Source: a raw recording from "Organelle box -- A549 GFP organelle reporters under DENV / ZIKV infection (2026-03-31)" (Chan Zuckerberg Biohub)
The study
An image collection of live A549 human lung adenocarcinoma cells, each well carrying one GFP-tagged organelle marker, filmed uninfected (two replicate wells) or after Dengue or Zika virus was added. It was made to follow organelles and cell shape over time in these conditions.

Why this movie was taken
It is one field of many, from uninfected control well A3, not chosen for what it shows. Left panel: GFP-tagged EEA1, a marker for early endosomes, as the archive's maximum projection, which may not span the cells' whole depth. Right panel: label-free phase of the same field, one plane, reconstructed from brightfield. Spinning-disk confocal, 0.352 µm per pixel. Only 4 frames, at 0, 6, 12 and 18 h after the first frame; cells can move, divide or detach unseen between them. Fluorescence is reduced in size and shown at fixed contrast with gamma 0.7, so the brightest parts can saturate. Bleaching, drift and focus are not corrected. There is no nuclear or membrane channel, and no channel reports infection. Fields of one well may overlap and are not independent replicates.

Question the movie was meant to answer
Without virus, how do the EEA1 signal and the number, shape and arrangement of the cells compare across the 18 h, as a reference for the infected wells?

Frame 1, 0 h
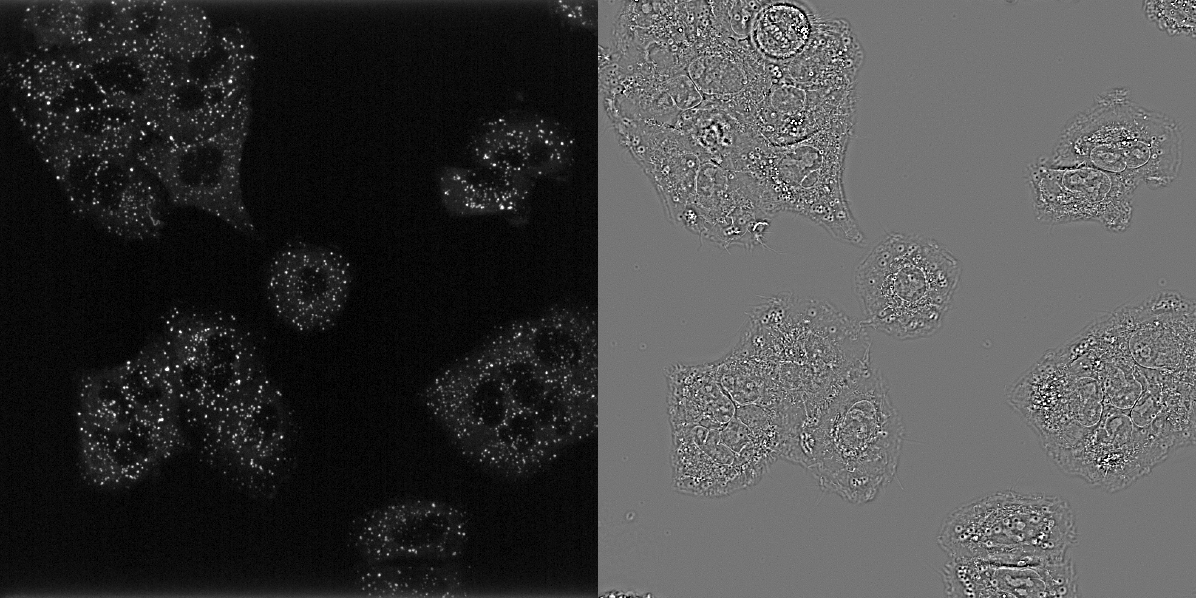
These A549 cells, which come from a lung adenocarcinoma and keep an epithelial habit, are resting in sub-confluent islands and carrying a scattered population of early endosomes. EEA1 is a long coiled-coil tether. In other work, it binds Rab5-GTP and, through its FYVE domain, the lipid PI3P on early endosomes (PMC12162657), where it captures incoming vesicles for fusion before cargo is recycled or sent toward lysosomes. Dengue and Zika enter by endocytosis, and most tracked Dengue particles pass through Rab5-positive early endosomes (PMC2592694), so these virus-free cells give the baseline for 18 h of endosome and cell-shape change.

Here EEA1-GFP marks many separate puncta through the cytoplasm, from near the nucleus to the cell margins, without one dominant perinuclear cluster. A weak haze is probably the unbound cytosolic pool, and nuclei appear as dark gaps. Cells differ: one at the large island's tapering corner has more haze and small, faint puncta, while the nearby lower cluster has brighter ones, perhaps reflecting expression level or endosome size.

Phase shows mostly flat, spread cells with clear nuclei, in islands, pairs and one nearly isolated cell that reaches the lower cluster by a single thin process, with open substrate to spread into. One rounded cell on the large island may be entering mitosis or detaching; a single frame cannot decide.

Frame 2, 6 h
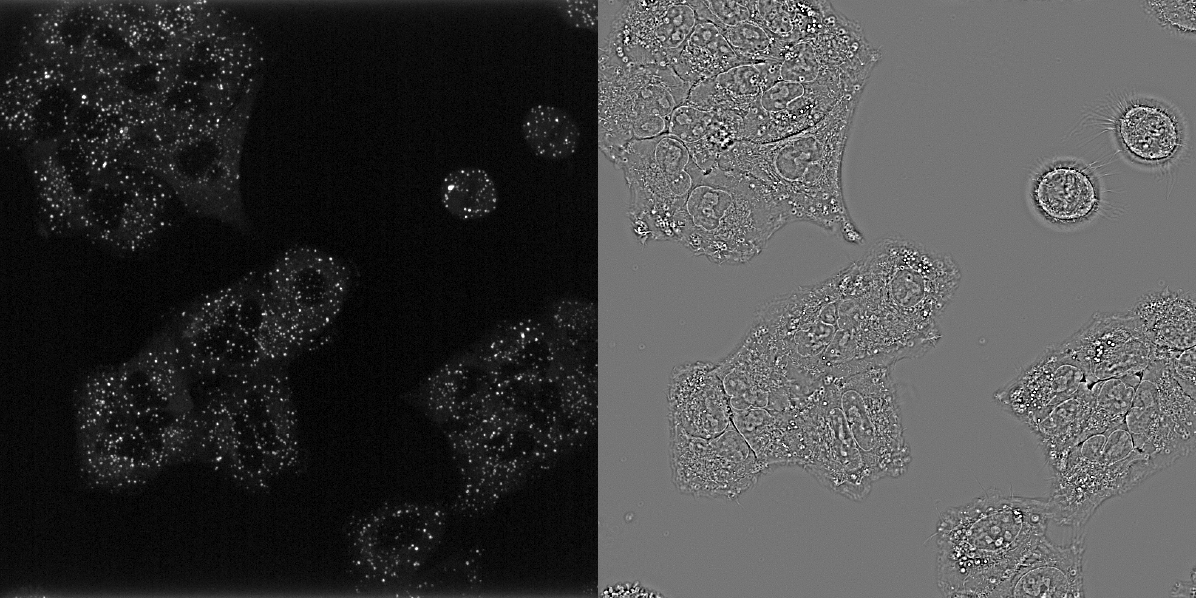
The islands are consolidating while the small pair probably enters mitosis. The cell that had reached the lower cluster only by a thin process now forms the cluster's broad tip. Its nucleus has hardly moved, so the cluster's cells probably spread across the gap to meet it. The right-hand island has likewise extended to touch the pair below.

The two cells at the position of the small pair have become separate spheres with fine radiating fibres, and their nuclear outlines are no longer visible. In other adherent cells, mitotic rounding follows disassembly of focal adhesions and leaves retraction fibres anchored to the old footprint (PMC9106588). Near-synchronous mitosis of sisters would fit, but cells losing adhesion round up on such fibres too (PMC10165398), so with no chromosome marker, detachment remains possible. Their EEA1 endosomes stay punctate, mostly near the rim in the lower cell, which also has one large bright spot, perhaps clustered endosomes.

The large island's rounded cell is gone and flat cells fill its place. Division and respreading would fit, but so would loss. Spread cells keep scattered EEA1 puncta at nearly the same density, so the early-endosome pattern looks stable.

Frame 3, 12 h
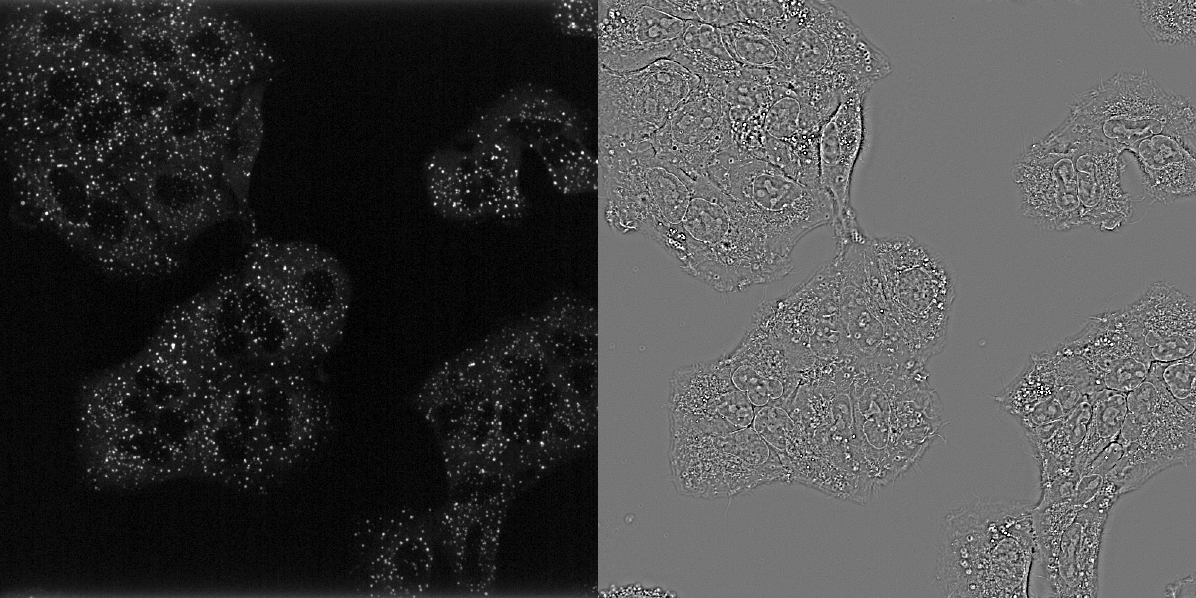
The two rounded cells have most likely divided and respread, which supports mitosis over detachment. A flat, connected group with about four nuclei now occupies their site, and the spheres and retraction fibres are gone. Division itself went unseen, and migration from outside the field could contribute. After mitosis, cells typically rebuild focal adhesions and push out lamellae. The lower-left cells in this group carry bright, dispersed EEA1 puncta with no single dominant spot, so the large spot seen at 6 h has probably dispersed, fused onward or been partitioned between daughters.

The large island has made a thin contact with the lower cluster, through a narrow spindle cell that lies along the island's free edge and ends where the tapering corner did. The spindle need not be the hazy corner cell itself: a flat, hazy cell beside it, also with faint puncta, has a large nucleus about 11 µm from where the corner cell's nucleus lay. The two may be its daughters, or one may be the corner cell and the other a neighbour stretched along the edge. Cells in the neck between the right-hand island and the lower pair have also elongated.

Elsewhere EEA1 endosomes remain scattered and punctate, so this virus-free baseline persists through growth and reshaping.

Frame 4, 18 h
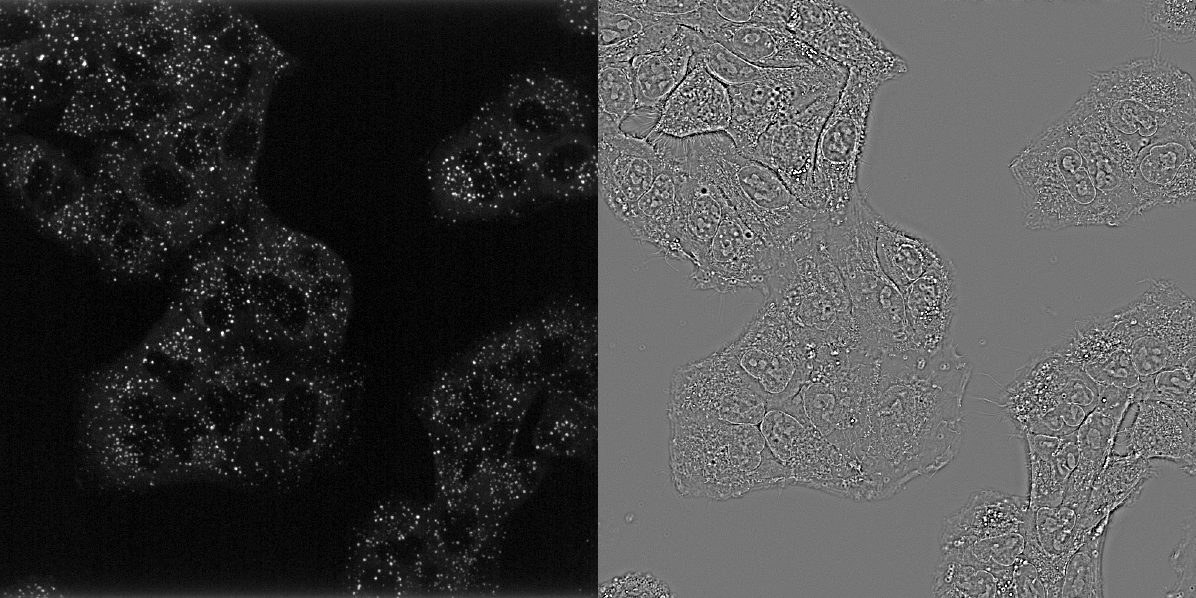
The A549 cells are joining into broader sheets while rearranging within them. The thin contact between the large island and the lower cluster has become a wide bridge of flat cytoplasm, probably through lamellar spreading and new cell–cell adhesion. The spindle cell now lies along the joined edge, so any stretching there was not a step toward detachment. The upper-right group has filled its notch and become more polygonal.

Cohesion is not uniform: small gaps have opened inside the large and right-hand islands. Beside each lies a cell with pulled-in, concave or straight edges and no visible nuclear outline, and fine fibres span from it to the neighbours, most clearly in the large island. These cells are probably retracting under actomyosin tension. Early mitotic rounding would fit, but no chromosome marker confirms it, and neighbours pulling apart is also possible. At the lower cluster's tip, two compact cells with smaller nuclei replace one cell with a large nucleus and are probably its daughters, though no division was caught.

EEA1-positive endosomes remain separate and scattered, with local bright groups beside some nuclei and sparser puncta in thin, spread margins. Across these four time points, cell arrangement changes far more than endosome pattern, which shows no general perinuclear collapse or lasting enlargement.

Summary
EEA1 tethers incoming vesicles at early endosomes and supports their fusion before cargo is recycled or sent toward lysosomes. In these virus-free A549 cells, that compartment stayed as many scattered puncta while the epithelial islands grew and rearranged. At 0 h the cells formed islands, pairs and one nearly isolated cell joined to the lower cluster by a thin process. By 6 h that cell was the cluster's broad tip, the right-hand island touched the pair below, and both cells of the small pair had rounded up on retraction fibres. By 12 h a flat group with about four nuclei occupied their site, so both probably divided and respread. A thin contact, through a spindle cell of uncertain origin, also linked the large island to the lower cluster, and by 18 h it was a broad bridge. Gaps had opened within islands by then, each beside a cell that had pulled in its edges, probably by contracting and perhaps on entering mitosis.

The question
The movie answers this partly. All four frames show EEA1 as separate, dispersed puncta, with differences between cells but no general perinuclear clustering or enlargement. Cells covered roughly 46, 50, 57 and 62% of the field at 0, 6, 12 and 18 h. Detected puncta rose from about 1,130 to 1,490, but their density stayed near 5.4–5.8 per 100 µm² of cell area and their typical size did not change. Mean EEA1 signal over cells fell by about 10%, which bleaching, focus or cell flattening could explain. Two other uninfected fields also filled in (52 to 75% and 59 to 80%) and kept dispersed puncta. The large spot in one rounded cell at 6 h was not seen again. Cell number probably rose: the small pair gave about four nuclei (0, 6 and 12 h), and two compact cells replaced one at the lower cluster's tip (12 and 18 h), although cells entering the field cannot be excluded. Most cells stayed flat, with temporary rounding and some elongation, while separate islands merged (12 and 18 h). One field, 6 h intervals and uncorrected bleaching and focus prevent a division rate and make the intensity and puncta values approximate.

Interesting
1. EEA1 brightness may be inherited. Puncta in the lower-left cell of the small pair, in the lower sphere at 6 h and in the cells at that site at 12 and 18 h were about 1.4–1.6 times as strong as the field's typical punctum. Daughters may keep the parent's expression level or endosome state. Confidence is moderate to low because lineage is assumed; track lineages every few minutes and measure puncta per cell alongside total EEA1.

2. The small pair rounded together. They may be sisters with matched cell cycles, or may share a local cue. Coincident rounding is clear at 6 h, but mitosis is only probable. Test with a chromosome marker and a cell-cycle reporter, comparing sisters with unrelated neighbours.

3. Islands merge while opening inside. Dark slits between right-hand island cells at 6 h precede a larger gap nearby at 18 h. At 18 h the gaps in both islands lie beside cells with no visible nuclear outline, with fibres reaching to their neighbours, so cells retracting as they enter mitosis may open them; tension exceeding local adhesion as cells move is the alternative. The gaps and fibres are clear, but the cause is a guess. Image E-cadherin, myosin and chromosomes, then ablate taut edges or inhibit contractility.

